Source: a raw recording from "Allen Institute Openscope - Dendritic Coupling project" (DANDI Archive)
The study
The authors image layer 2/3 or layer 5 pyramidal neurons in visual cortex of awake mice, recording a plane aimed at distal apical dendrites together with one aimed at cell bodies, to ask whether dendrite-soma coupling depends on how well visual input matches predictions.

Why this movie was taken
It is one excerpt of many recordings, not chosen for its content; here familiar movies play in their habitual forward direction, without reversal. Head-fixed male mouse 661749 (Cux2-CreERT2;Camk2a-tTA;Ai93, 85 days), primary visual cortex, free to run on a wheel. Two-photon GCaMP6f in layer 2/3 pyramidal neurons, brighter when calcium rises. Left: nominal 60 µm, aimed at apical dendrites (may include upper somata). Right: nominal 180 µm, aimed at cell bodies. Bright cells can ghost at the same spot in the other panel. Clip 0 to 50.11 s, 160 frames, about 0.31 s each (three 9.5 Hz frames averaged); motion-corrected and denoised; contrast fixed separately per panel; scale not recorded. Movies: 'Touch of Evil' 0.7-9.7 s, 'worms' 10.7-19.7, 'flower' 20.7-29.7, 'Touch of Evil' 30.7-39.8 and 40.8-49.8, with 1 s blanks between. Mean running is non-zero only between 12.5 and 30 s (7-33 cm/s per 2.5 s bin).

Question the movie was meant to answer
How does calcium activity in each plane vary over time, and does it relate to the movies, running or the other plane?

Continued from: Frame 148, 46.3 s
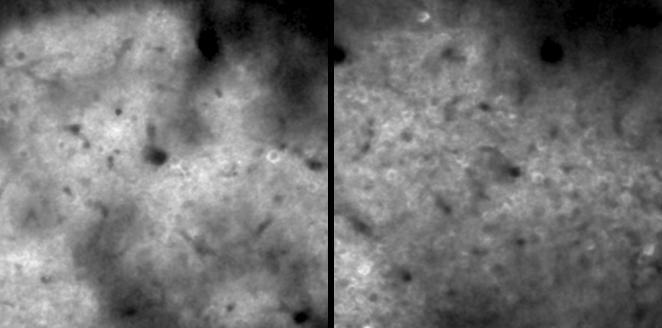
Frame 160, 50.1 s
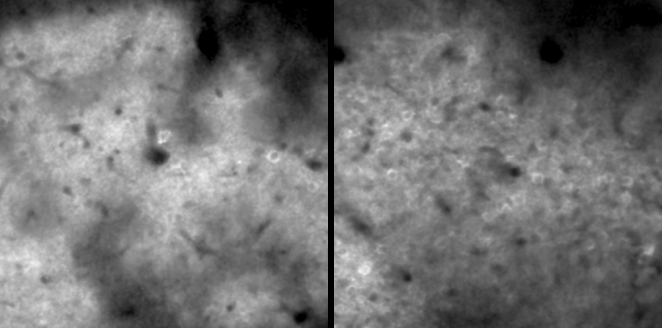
The deep-plane neurons stay sparse late in the third 'Touch of Evil', and the bursts that do occur repeat the first showing. The far-border soma fades by 47.6 s, and the near-edge cell declines over about a second. A central soma that fired late in earlier films flickers weakly at 48.5 s. Two deep somata near the edge are bright at 48.8 s, one saturated, and have largely faded by 49.5 s; the same two brightened at 8.8 s, at the same moment of the film, so they probably respond to its content.

In the shallow plane, a soma beside the large vessel rises from 49.2 s, saturates at 49.5 s, then dims to a ring. It has no bright deep match, so it is probably a real upper neuron, and it too brightened, more weakly, at 9.5 s. Film-locking therefore extends to the upper somata. A faint distant streak at 49.5 s may be a dendrite, but nothing connects them. The animal is not running.

The third cell's expected moment has now passed with no clear response, and the fourth cell's too, so locking is real for some cells and absent for others. The background of both planes rises by 2 to 4% around 47.0 and 49.5 s, while the long-visible upper soma holds its ring.

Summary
Layer 2/3 pyramidal neurons admit calcium when they spike, GCaMP6f brightens, and the signal fades as calcium is cleared. Here they worked mostly as a sparse relay. During the first 'Touch of Evil', deep-plane somata fired one or a few at a time while their neighbours stayed quiet. One cell was saturated at 12.0 s, early in 'worms'. After running began, fine shallow processes lit by 16.7 s, and a loose volley of about ten deep somata plus two shallow ones followed at 17.0-18.0 s. Busier, overlapping relays continued through the next blank and 'flower' (21.4-29 s). The background of both planes rose together, by up to 7-8% at 17.3, 21.7 and (about 6%) 26.8 s, and returned near rest by 30.3 s, as the movie and running ended. Sparse bursts returned without running: the fourth film replayed the 'flower' sequence, and the fifth replayed part of the first film's. The long-visible upper soma burst strongly at 38.8-40.3 s, and another shallow soma fired at 9.5 and 49.5 s.

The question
Activity varies over time as sparse, staggered somatic transients, with a few somata and brief processes in the shallow plane. The film relation is strong for part of the population. Five of 16 deep sites active in the third 'Touch of Evil' fired within a frame of the same time in the first (3.5, 3.8, 8.8 s), against at most two by chance, though the third and fourth cells of the first showing did not recur. The film logged as the second 'Touch of Evil' matched 'flower' instead (16 of 24 sites) and the first showing not at all. In two other recordings from this dataset, logged titles also fail to predict which clips evoke matching sequences, so the titles need checking.

Running accompanied the richest activity: about six deep events per second at 16.6-29.7 s, against one to three in films without running. But the first four seconds of running were as sparse as rest, and running happened once. Coupling between planes is not established. Their backgrounds rise together, but signal shared between panels could contribute, many shallow spots are probably ghosts, and no dendrite was traced to a deep soma.

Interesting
First, the matching sequences in the third and fourth films allow a comparison of one sequence with and without running. About 55 deep sites were active during 'flower' and 24 in its apparent repeat, and most repeating cells were dimmer. Running gain could explain this; it increases visual responses in other work (PMC5030095). Adaptation or focus could too. Confidence is high for the repeat and low for the cause. Verified titles and interleaved running and still repeats would test it.

Second, a thin process pointing toward the upper soma peaked with it at 22.1 s, but stayed nearly dark during that soma's saturating bursts at 17.6 and 38.8 s and built up over seconds. It may belong to another neuron, be an axon or have drifted into focus. If it is that soma's dendrite, spikes do not always fill it: in layer 5 neurons of this area, many somatic transients attenuate before the tuft (PMC6974354). Confidence in the pairing is low. Volumetric imaging of sparsely labelled cells would test it.

Third, fine shallow processes lit at 16.7 s, just before the somatic volley and the largest shared background rise, and weakened as a new soma rose. Local dendritic events or active axons could precede somatic recruitment. Confidence is low from one event. Faster imaging, with dendrites and axons labelled separately, across many running bouts would test it.

